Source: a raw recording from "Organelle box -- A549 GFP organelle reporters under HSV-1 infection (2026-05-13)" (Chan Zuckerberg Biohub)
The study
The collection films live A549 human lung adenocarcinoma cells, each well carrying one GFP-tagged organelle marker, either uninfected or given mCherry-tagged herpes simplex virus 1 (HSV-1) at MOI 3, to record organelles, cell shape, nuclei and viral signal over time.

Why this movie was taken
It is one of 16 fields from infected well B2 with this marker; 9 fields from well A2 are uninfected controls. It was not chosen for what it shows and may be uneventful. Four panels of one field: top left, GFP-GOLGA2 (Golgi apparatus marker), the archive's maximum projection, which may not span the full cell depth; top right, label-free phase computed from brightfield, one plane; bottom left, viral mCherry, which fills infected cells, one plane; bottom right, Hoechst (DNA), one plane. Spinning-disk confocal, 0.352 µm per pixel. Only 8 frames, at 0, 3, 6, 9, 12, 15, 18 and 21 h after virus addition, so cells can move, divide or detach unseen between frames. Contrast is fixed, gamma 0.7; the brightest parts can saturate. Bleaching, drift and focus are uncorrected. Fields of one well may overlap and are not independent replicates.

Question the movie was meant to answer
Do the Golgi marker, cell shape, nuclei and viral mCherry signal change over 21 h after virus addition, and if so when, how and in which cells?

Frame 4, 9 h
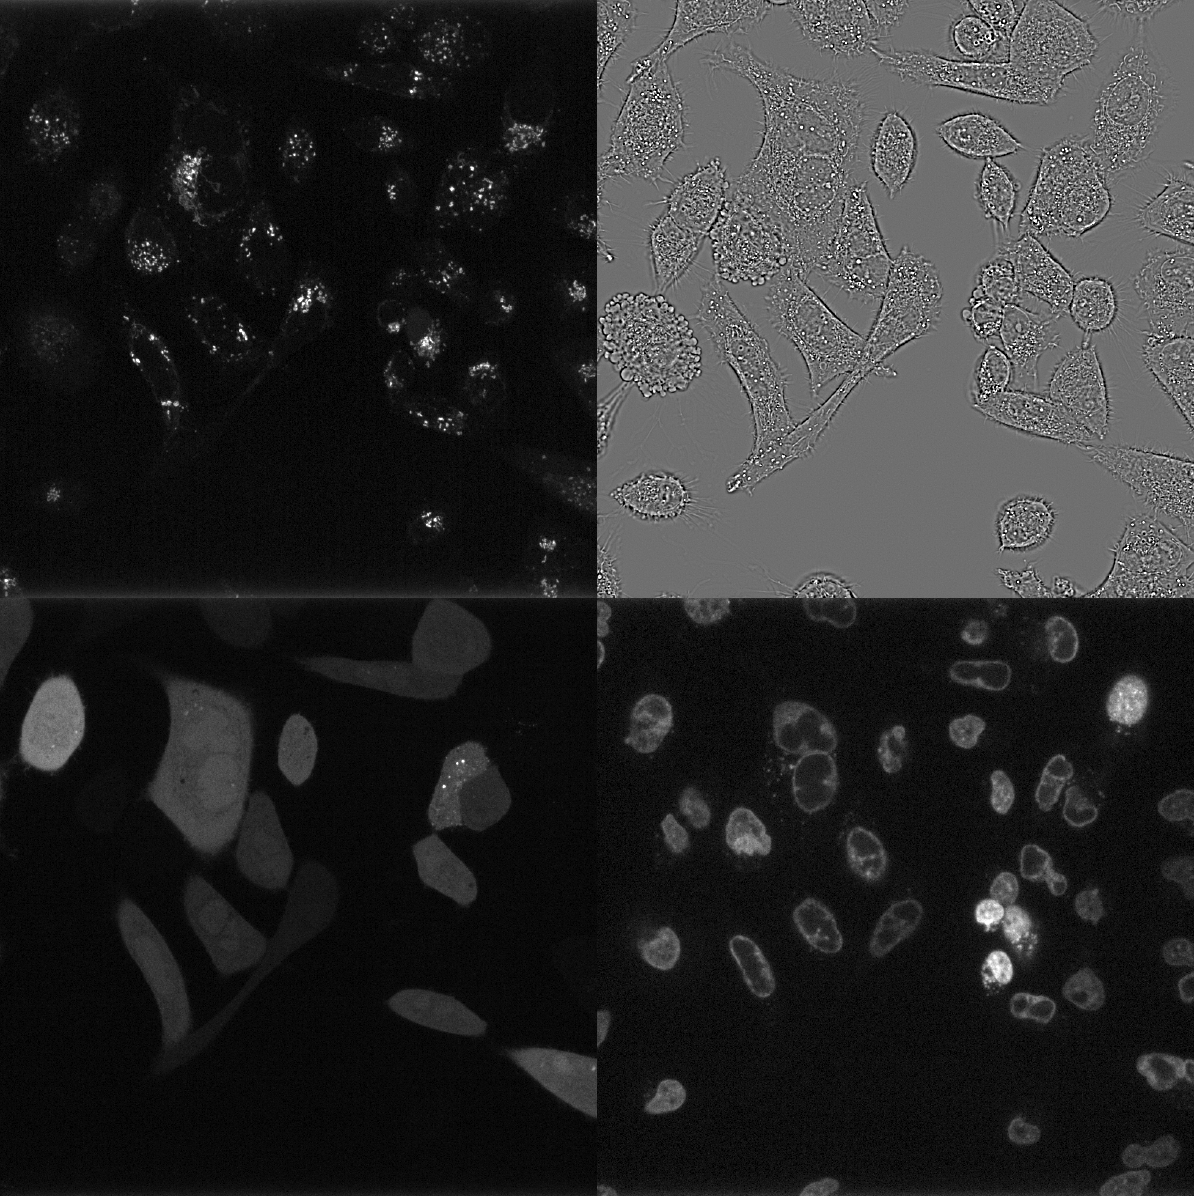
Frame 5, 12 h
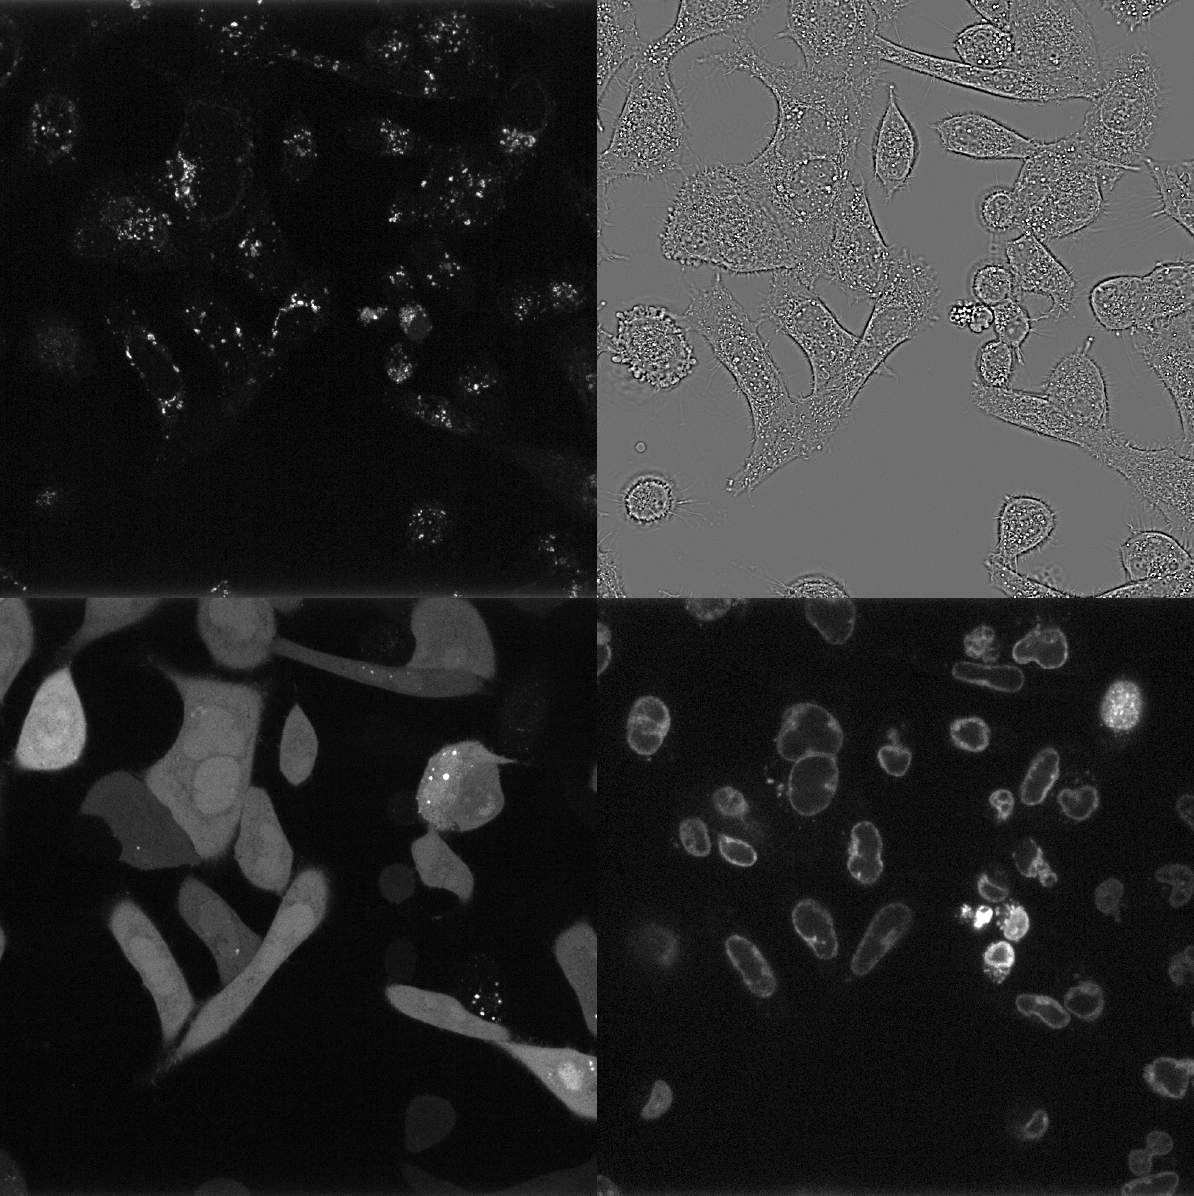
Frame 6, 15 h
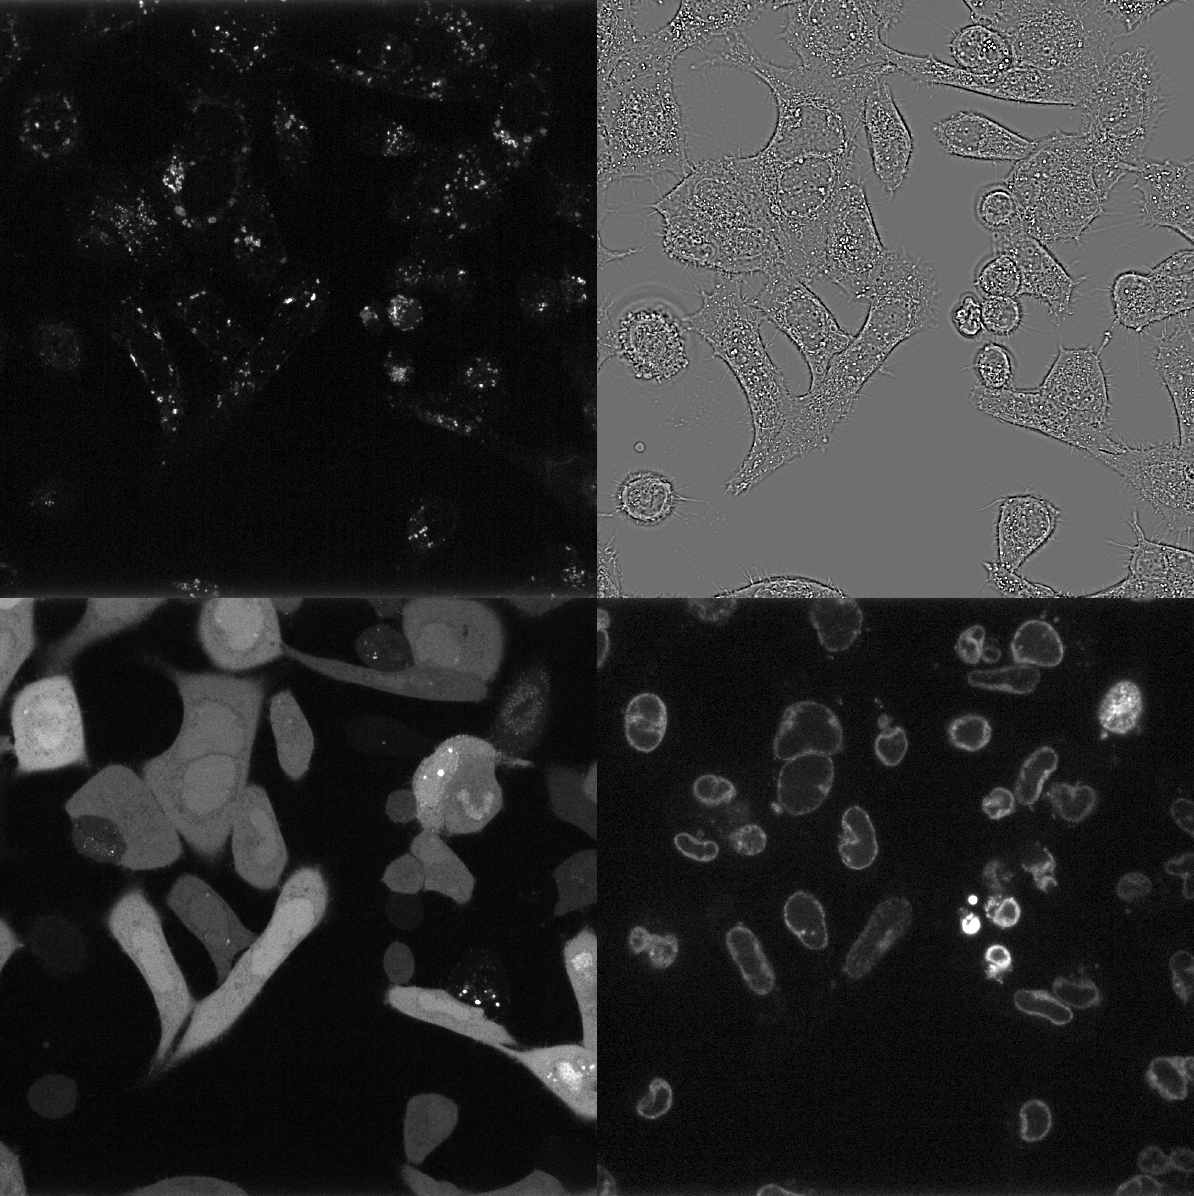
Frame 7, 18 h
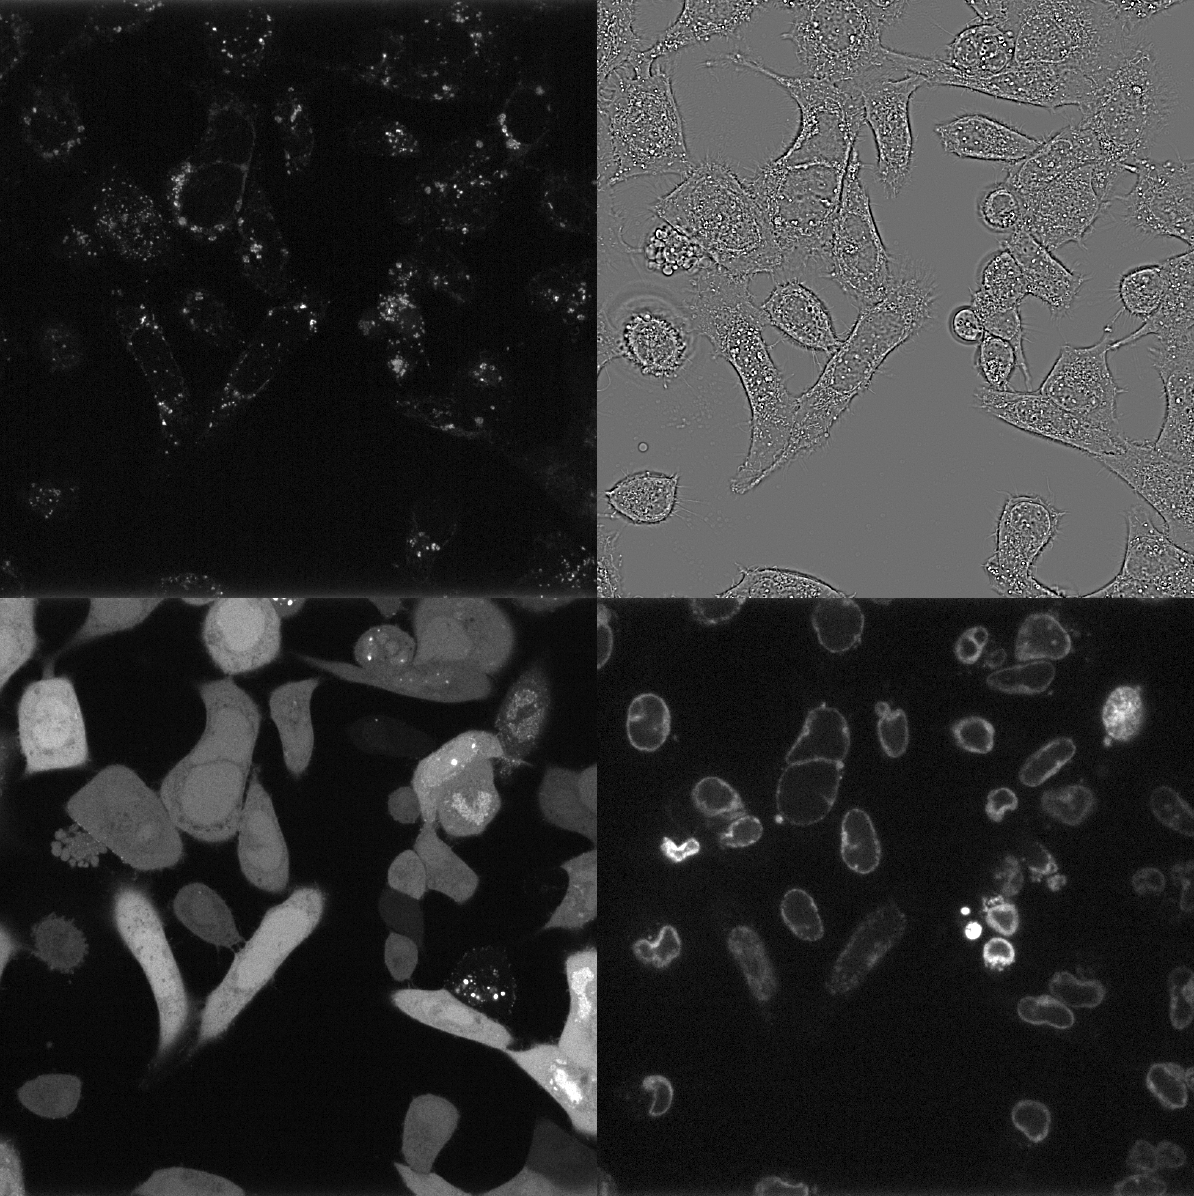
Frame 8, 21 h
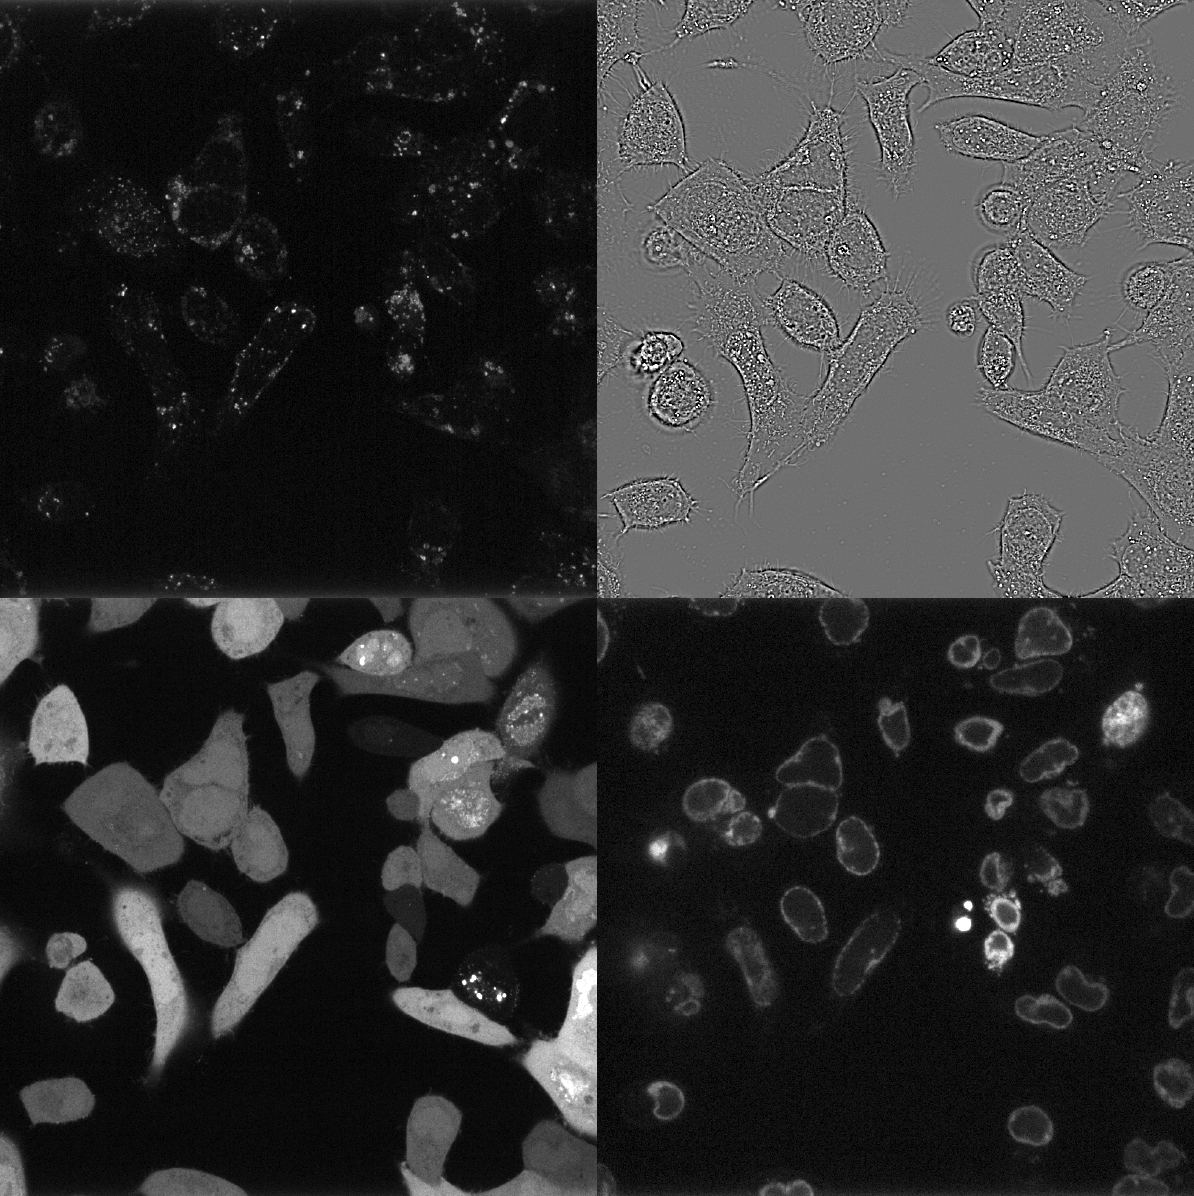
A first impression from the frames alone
Intense nuclear mCherry puncta with almost no diffuse reporter. From 12 to 21 h this cell shows a few very bright mCherry puncta inside a nucleus with rim-like chromatin. Its cytoplasm stays near background, although touching neighbours fill evenly. The puncta persist over four frames, so they are not a passing speck. The background says mCherry fills infected cells, so this is unexplained. Inference: the reporter may be retained on a nuclear structure (capsid assembly or replication site), may aggregate, or may come from a viral variant carrying a different fusion. A stalled infection that makes nuclear products but little soluble reporter is also possible.

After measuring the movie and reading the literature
Viral glow clumps in one cell's nucleus
In one herpes-infected cell out of 134 nuclei measured, the red viral signal gathered in growing bright clumps inside the nucleus and hardly filled the cell, although clumps together with even filling were common; why this cell differed was not tested.

The tests that would identify the tagged protein or show a mixed stock (construct record, staining, photobleaching, sequencing) cannot be run on these files. What follows separates what is seen from what is guessed.

Seen. Up to 9 h the cell shows no red signal beyond background. By 12 h its chromatin has moved to the nuclear rim, as in productive HSV-1 infection, and bright mCherry bodies sit inside that rim. Over four frames 36 of 37 bright detections, all from this one cell, fall inside the nuclear outline, which covers about a third of the searched area. Their summed signal grows from 5,687 to 20,692 units, a lower bound because the display saturates. Diffuse signal reaches only 3.0 in the nucleus and 1.4 in the cytoplasm at 21 h, against 1.0 background and 47 in neighbours. GFP and Hoechst are not raised at the bodies. Both mCherry and Hoechst are single planes, so projection did not place the bodies in the nucleus. The first reader missed fine dim dots through the cytoplasm and, late, along the cell edge.

How common. At 21 h, 46 of 134 infected nuclei have at least three strong puncta, and 0 of 90 control nuclei have any. Nearly all punctate nuclei also hold diffuse mCherry. This cell is the only one of the 46 below 5% diffuse, so the striking form is 1 of 134, and 0 of the 3 other infected fields has it.

Inferred. The nearest precedent is tagged VP26, the small capsid protein, which forms nuclear aggregates in infected cells (PMC3432071; PMC4664988); tagged capsids also give cytoplasmic and membrane-associated signal (PMC5977239). The record does not name the construct.

Why so little diffuse signal? Two reporter forms, one structural and one soluble, would fit, as in a deliberate pair of red pseudorabies reporters (PMC3116869). Fifty nuclei with more than 10% diffuse signal and no strong punctum argue for it, but a single plane can miss puncta. Other measurements go against it: the punctate share rises with diffuse level, from 2 of 14 to 18 of 36, and one dim punctate cell picked in each of four fields later filled. Variation of one product with infection stage or dose is at least as likely.

Limits: one well, possibly overlapping fields, 3 h gaps, saturation, approximate segmentation, and one cell. The practical lesson is modest: in these four fields mCherry is not always a uniform fill, so intensity should be read with care as a measure of infection. The bodies themselves most likely belong to a known kind.

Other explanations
1. Two reporter forms, structural and soluble, from a mixed or recombined stock or a two-cassette virus (about 30%). For: the three appearances in one well and the saturation argument. Against: nearly puncta-only is 1 of 134; the diffuse level is a continuum; puncta and diffuse signal rise together rather than separately; early punctate cells fill later. The saturation argument is weakened by single-plane imaging.
2. Proteolytic release of soluble mCherry from one fusion, weak in this cell (about 10%). Not testable here.
3. Stalled infection (about 10%). For: little soluble reporter. Against: marginalised chromatin as in fully infected neighbours, edge dots, growing puncta.
4. mCherry aggregates of no viral meaning, or uptake from neighbours (about 7%). Against: 36 of 37 bright detections inside the nuclear outline. Some fine cytoplasmic or edge dots could still be attached or taken-up virions.
5. Autofluorescence, bleed-through, hot pixels or debris (<3%). Against: controls, no GFP/Hoechst match, onset between 9 and 12 h, growth over four frames.

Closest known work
Nearest, PMC3432071 (opened, passages only): FP-tagged VP26 makes nuclear aggregates in HSV-1-infected cells, often without capsids, depending on FP, tag position, cell type and infection stage; an mRFP-VP26 HSV-1(F) also aggregates late. Same: bright nuclear bodies. Differs: one known fusion there; unknown construct here, with soluble filling dominating many cells. Left as new: only that, in a stock described as filling cells, 1 of 134 nuclei kept puncta with almost no diffuse signal to 21 h.
PMC4664988 (opened, passages): review; assemblons are dead-end capsid-protein aggregates linked to expression and FP dimerisation; homologous FPs recombine between genomes.
PMC3116869 (opened, passages): in pseudorabies, a VP26-mRFP virus labels nuclei while a second virus's dTomato fills cells. Same contrast, but deliberate and in neurons.
PMC5977239 (opened, passages): VP26-mNeonGreen HSV-2 gives cytoplasmic puncta, nuclear and membrane-associated fluorescence, like the edge dots here; some VP26 fusions revert to non-fluorescent virus.
PMC5977213 (search abstract only): HSV-1 recombination assessed with FP cassettes.

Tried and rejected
First segmentation failed: merged puncta were taken for a neighbour cell at 18 and 21 h; redone in a check. An earlier list of 'punctate and dim' nuclei included false cases: a check crops of main (208,407) and B2_14 (309,367) show diffuse filling without clear puncta, so that count is not used. Unrestricted peak list was dominated by noise in bright neighbours. GFP/Hoechst bleed-through rejected. Some punctate B2_0 cells (near y 100, x 480) have condensed, irregular chromatin with puncta outside it, so not every punctate cell is a nuclear case. My first leaning to two reporter forms (50%) was lowered because the punctate share rises with diffuse level. Searches for a described mixed mCherry HSV-1 stock found no match.

